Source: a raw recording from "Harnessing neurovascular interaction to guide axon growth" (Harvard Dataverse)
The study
The authors grow microvessels from human brain endothelial cells (hCMEC/D3, unlabelled) and GFP-labelled human brain pericytes in a collagen/hyaluronan hydrogel, and test their barrier and their use in directing axon growth. No neurons or axons are described in this assay.

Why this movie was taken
It is one of several stage positions in a barrier assay. 4-kDa FITC-dextran is perfused through the gel, outside the vessels, and fluorescence inside and outside lumens is compared over time. Other recordings in the collection add thrombin; the condition, culture age and pump rate here are unknown. Cells and dye are inferred from the paper. Grey is 488 nm fluorescence: GFP (bright cells) and dextran (diffuse) share this channel, and dye-excluding cells or lumens would look dark. A field need not contain a lumen. Single confocal plane, 1.24 µm/pixel (about 635 µm across), 95 frames, 6.4 s apart, 0 to 10.0 min. Time 0 is frame 1; perfusion onset is unrecorded. Contrast is fixed (gamma 0.7). Frames are not registered, so gel or focus drift can shift cells or take them out of the plane.

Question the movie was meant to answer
How does the fluorescence in the gel and in any cells or lumens change during dextran perfusion, and does the dye enter or stay out of them?

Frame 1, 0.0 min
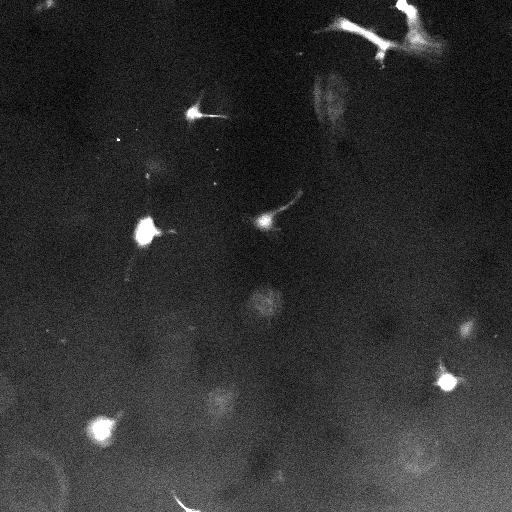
The system is a model of the brain's capillary wall. Brain endothelial cells in a collagen/hyaluronan gel can assemble into tubes, sealed by tight junctions between neighbours, while pericytes extend processes that in tissue wrap and stabilise the vessel. The 4-kDa dextran is small enough to move through the hydrated gel by diffusion and flow, but it does not readily cross plasma membranes. To reach a lumen from the gel it would mainly have to slip between endothelial cells, so slow filling of a dark lumen would report junctional leak.

Here the GFP pericytes are sparse and mostly solitary. Several have compact bodies with one to three thin processes, as expected of cells gripping or probing the matrix, while one group is elongated and branched, with its arms in contact or overlapping. Fainter, blurred bodies are probably pericytes above or below the plane.

The gel is unevenly bright, with more diffuse signal on the side beyond the rounded pericytes than around the branched group. Dextran may already be arriving from that side, though uneven illumination could look similar. A few weak dark patches might be unlabelled endothelial cells excluding dye, but I see no clear lumen, so barrier function cannot yet be judged.

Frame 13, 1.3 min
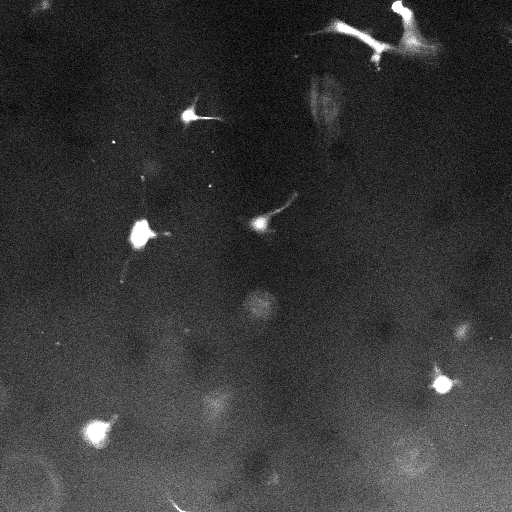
Dextran is probably building up in the gel: between the pericytes, the diffuse signal has risen by roughly 30% with no sharp front, adding most in the half that was already brighter. That strengthens the idea that dye is arriving from that side, because a fixed illumination pattern would not brighten with time. A dextran of this size diffuses at about 130–150 µm²/s in water (PMC3821608), or roughly 100 µm in a minute, so a shallow, spreading gradient is plausible.

Several soft dark patches stand out slightly more as their surroundings brighten, as expected if unlabelled endothelial cells or small lumens exclude dye. None has a resolved wall, so they cannot yet report junctional leak.

The pericytes keep their shapes and spacing while all shift together by about 6 µm. Independent crawling would not be so uniform. Neighbouring fields shift by a similar amount in the same direction, so the stage or the whole device is probably drifting. One pericyte's fine process looks clearer, more likely through a slight focus change than growth.

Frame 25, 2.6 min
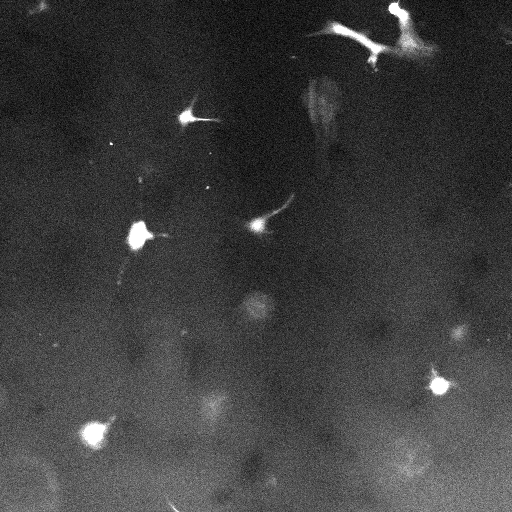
The gel keeps taking up dextran without a sharp front: the diffuse signal rises by nearly a fifth over this interval. The largest absolute gain is around the rounded pericytes, but the gel around the branched group, though still darker, rises by a similar proportion. That fits dye spreading from one side down a shallow gradient that now spans the whole field.

The dark patches among the rounded pericytes persist. Their interiors brighten only in step with the gel, staying about a quarter dimmer than it, so they are not visibly filling. Unlabelled endothelial cells with intact membranes would exclude dextran this way, with stray light from gel above and below brightening the patch. With no resolved wall or lumen, this is not yet evidence of tight junctions.

The pericytes hold their shapes and again move together, now by about 4 µm, as the neighbouring fields do, so stage or device drift remains likely. The blurred body above one rounded pericyte and the small out-of-focus pericyte at the side both dim while other GFP cells do not, so the plane is probably also moving slowly in depth.

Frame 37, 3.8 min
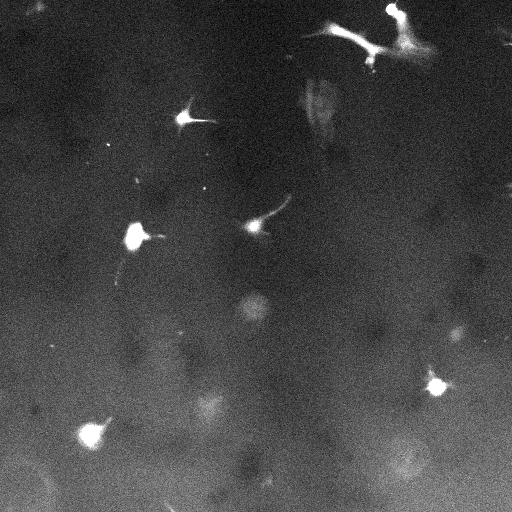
The gel keeps gaining dextran at an undiminished rate: the diffuse signal rises by almost another fifth, with the largest absolute gain around the rounded pericytes, while the gel near the branched group stays dimmer but rises by about the same proportion. There is still no front, as expected of a small tracer spreading down a shallow gradient from a steady supply.

The dark patches stay darker than the gel by the same fraction as before, including one between the two mid-field pericytes and one beside the lower rounded pericyte. They look clearer mainly because a fixed fractional shadow is easier to see in a brighter gel, as expected of unlabelled bodies that exclude dye. None shows a wall or lumen, so junctional leak remains untested.

The pericytes keep their overall form and move together by another 4 µm or so. Two blurred GFP bodies, one above a rounded pericyte and one at the side, dim further, so the focal plane is probably still moving slowly. Dimming or brightening of a single structure therefore cannot by itself be read as dye exchange or as process growth.

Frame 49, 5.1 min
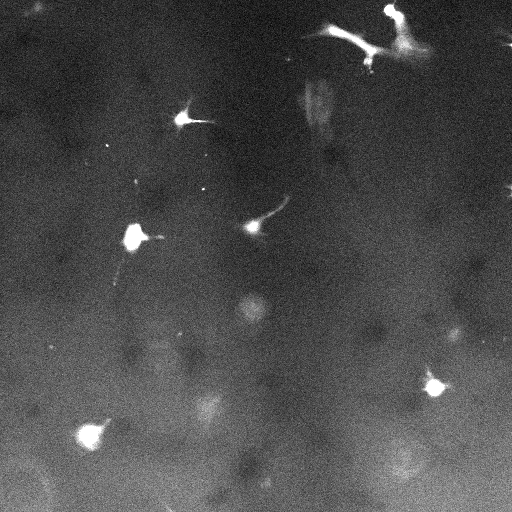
Dextran loading goes on steadily: the gel gains about another sixth over this interval and has roughly doubled its diffuse signal since the start. The gel around the branched group stays dimmer, but it too brightens, by about a fifth, so dye is reaching the far side. Part of the remaining unevenness may come from illumination or overlying material.

The dark patches persist, including the pair between the two rounded pericytes at the side, and remain about a quarter dimmer than the gel beside them while both brighten together. This is informative: a 4-kDa tracer should cross a freely permeable region some 30 µm wide within seconds. After five minutes, these patches are therefore more likely dye-excluding cell bodies, or shadows of cells out of plane, than gel still waiting to fill. With no resolved endothelial wall, they still do not show tight-junction sealing.

The pericytes hold their forms and shift together by only about 2 µm, less than before, so the stage or device drift may be easing. No process clearly grows or retracts.

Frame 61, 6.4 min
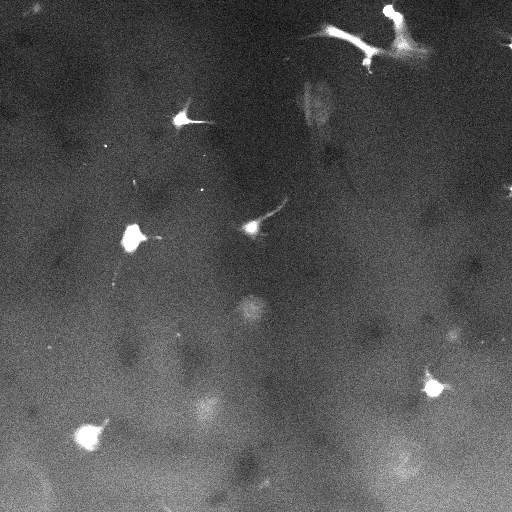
Dextran is still accumulating in the gel at a near-constant rate: the diffuse signal rises by about 15% around and between the pericytes, and by about a fifth in the dimmer gel around the branched group. Supply therefore still exceeds washout, and the gel is not near a plateau. The GFP of in-focus processes does not brighten in step, so a change in detector gain would not explain the rise.

The more useful evidence is cellular. The dark patch below the blurred cell carries a thin dark extension, which was already faintly present earlier and is easier to see now that the gel is brighter. A body with a tapering process fits an unlabelled cell, probably endothelial, whose membrane keeps dextran out, better than a pocket of unfilled gel. The pair of patches between the rounded pericytes also keeps its contrast. No patch shows a wall enclosing a lumen, so this supports exclusion by cells, not junctional sealing.

The pericytes keep their form and shift together by about 1.5 µm. Their fine processes neither extend nor retract.

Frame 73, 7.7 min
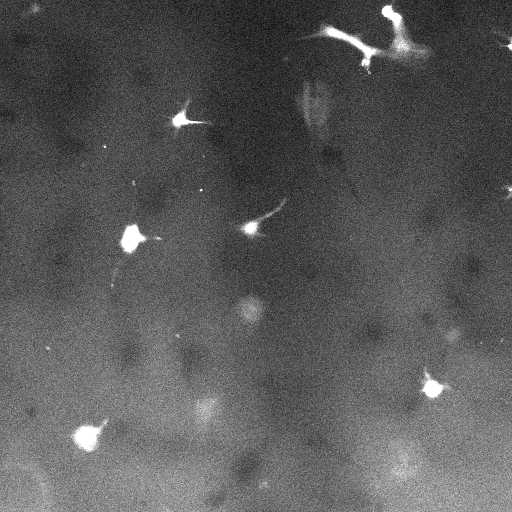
The gel continues to load with dextran: the diffuse signal rises by about another 15%, at least as fast as in earlier intervals, and the dimmer gel around the branched pericytes rises by nearly a fifth. Supply still exceeds washout. The far side gains proportionally more than the near side, so the gradient is slowly evening out in relative terms, as expected while dye spreads across the field.

The dye-excluding bodies hold. The pair between the rounded pericytes remains about a quarter dimmer than the gel, and the body below the blurred cell keeps its tapering extension, with near and far parts both present and no longer than before. Intact membranes of unlabelled, probably endothelial, cells remain the best explanation, although the patches also brighten along with the gel, so they are not signal-free. No wall or lumen is resolved, so junctional leak is still untested.

The pericytes keep their shapes and shift together by only about 1 µm. The rounded pericyte's fine lower process keeps its length, its tip no farther out.

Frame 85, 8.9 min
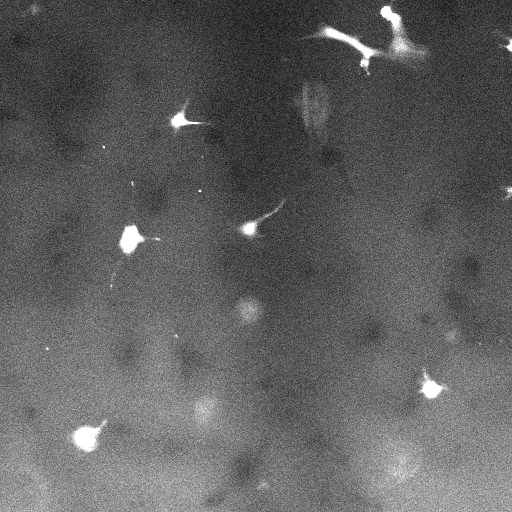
The gel is still gaining dextran, with no sign of a plateau: the diffuse signal rises by about a tenth, well above its frame-to-frame variation, and the dimmer gel around the branched pericytes rises by about 15%. It remains darker, but the relative gap keeps narrowing as dye spreads. The dye-excluding patches, including the pair between the rounded pericytes, keep the same fractional contrast with the brightening gel. Progressive leak into them would have eroded it, so the unlabelled cells probably still have intact membranes. No endothelial wall or lumen is resolved, so paracellular leak remains untested.

The cell below the blurred pericyte-like body keeps its form, with its dark extension still running away from it. The blurred cell's tail ends beside this dark body, as it did earlier. That lasting adjacency makes contact between a pericyte and an unlabelled cell possible, but overlap in depth would look similar.

The pericytes keep their shapes and shift together by about 1 µm. The small blurred pericyte at the side dims a little more, again probably through focus.

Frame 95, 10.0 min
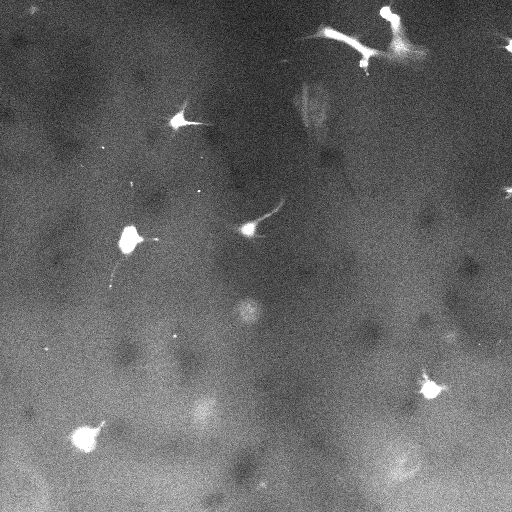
Dextran is still entering the gel when the recording ends: the diffuse signal rises by about 8% in this last minute, much the same rate as before, and the dimmer gel around the branched pericytes gains about a tenth. Over ten minutes the gel's signal has grown roughly threefold, by about equal amounts in each half, and roughly fourfold near the branched group. The gel was loading steadily, not equilibrating.

The dye-excluding patches, including the pair between the rounded pericytes, end about as much darker than the gel, in proportion, as they began, as expected if unlabelled, probably endothelial, cells keep intact membranes. Their own signal has also tripled, probably light from dye above and below, so complete exclusion cannot be shown. With no resolved endothelial wall or lumen, this field suggests exclusion by cells but does not test tight-junction leak.

The blurred cell's tail still ends beside the dark body, so contact remains possible but unproven. A rounded pericyte's lower process looks more continuous without its tip advancing, which fits slow focus drift better than remodelling. The shared shift is now under 1 µm. No pericyte visibly migrates, extends or rounds up.

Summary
Pericytes sit in a hydrated gel that takes up small dextran, while unlabelled, probably endothelial, cells appear to exclude it. Diffuse signal rises in every interval at a nearly constant rate, about threefold overall above the display's dark level and about fourfold in the dim gel around the branched group. It stays strongest around the rounded pericytes, but the dim side gains proportionally more. This fits dye arriving from one side and spreading without a sharp front. The GFP of in-focus processes does not rise in step, so a change in detector gain would not explain it. As the gel loads, soft dark patches that were barely visible at 0.0 min become clear, including a pair between two rounded pericytes, because their fixed fractional contrast is easier to see in a brighter gel. One dark body below the blurred cell carries a thin extension throughout, faint at first. The pericytes keep their form. All move together by about 22 µm, nearly half of it by 2.6 min, and two neighbouring fields move almost identically, so stage or device drift explains this better than migration. Two blurred GFP bodies fade steadily, a sign of slow focus drift.

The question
The movie answers this partly. The gel gains fluorescence throughout and had not reached a plateau by 10.0 min. Most scattered bodies stay about 20–30% darker than the gel beside them from the first minutes to the end. Progressive filling would have reduced that contrast, so intact membranes are the likeliest reason. Their own signal still triples in step with the gel. Out-of-focus dye would do this, but some early, proportional entry cannot be excluded. A few patches in the dimmest gel lose some contrast, which could be focus, the detector's dark level or slight entry. Bright GFP hides any dye in or on the pericytes. A faint bright ring about 75 µm across at the field's edge has an interior that matches the gel from the start; it is probably a defocused cell, and cannot be read as a sealed lumen. No endothelial wall enclosing a dark lumen is resolved, so paracellular leak and tight-junction barrier function are not tested here.

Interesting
1. Several dark bodies lie in a loose, curving row near the small blurred pericyte at the side. They hold their places from about 1.3 min to the end. They could be endothelial cells in an early cord, or separate cells aligned by chance. A neighbouring field shows thin, branching dark strands, so cord-like structures may exist in this device. Low confidence. A z-stack with CD31 and nuclear staining would decide.

2. A dark patch lies at the tip of the upper pericyte's long process from about 1.3 min, and a faint dark streak leads away from it to a second patch. The blurred cell's tail likewise ends beside the dark body below it throughout. Both may be pericytes touching unlabelled endothelial cells, which could mark early recruitment; in brain capillaries the two cell types adhere through N-cadherin (PMC12255523). Overlap in depth is equally possible, so confidence is low. Labelled endothelial cells and N-cadherin staining, imaged in 3D, would test contact.

3. Uptake is close to linear over ten minutes, with equal gains in each half. A gel filled from a constant nearby source should slow as it approaches equilibrium, so the field is probably early in its loading, or the supply is still rising. The linearity is well supported, the cause is not. A longer recording with a known perfusion start and a dye calibration would separate these.

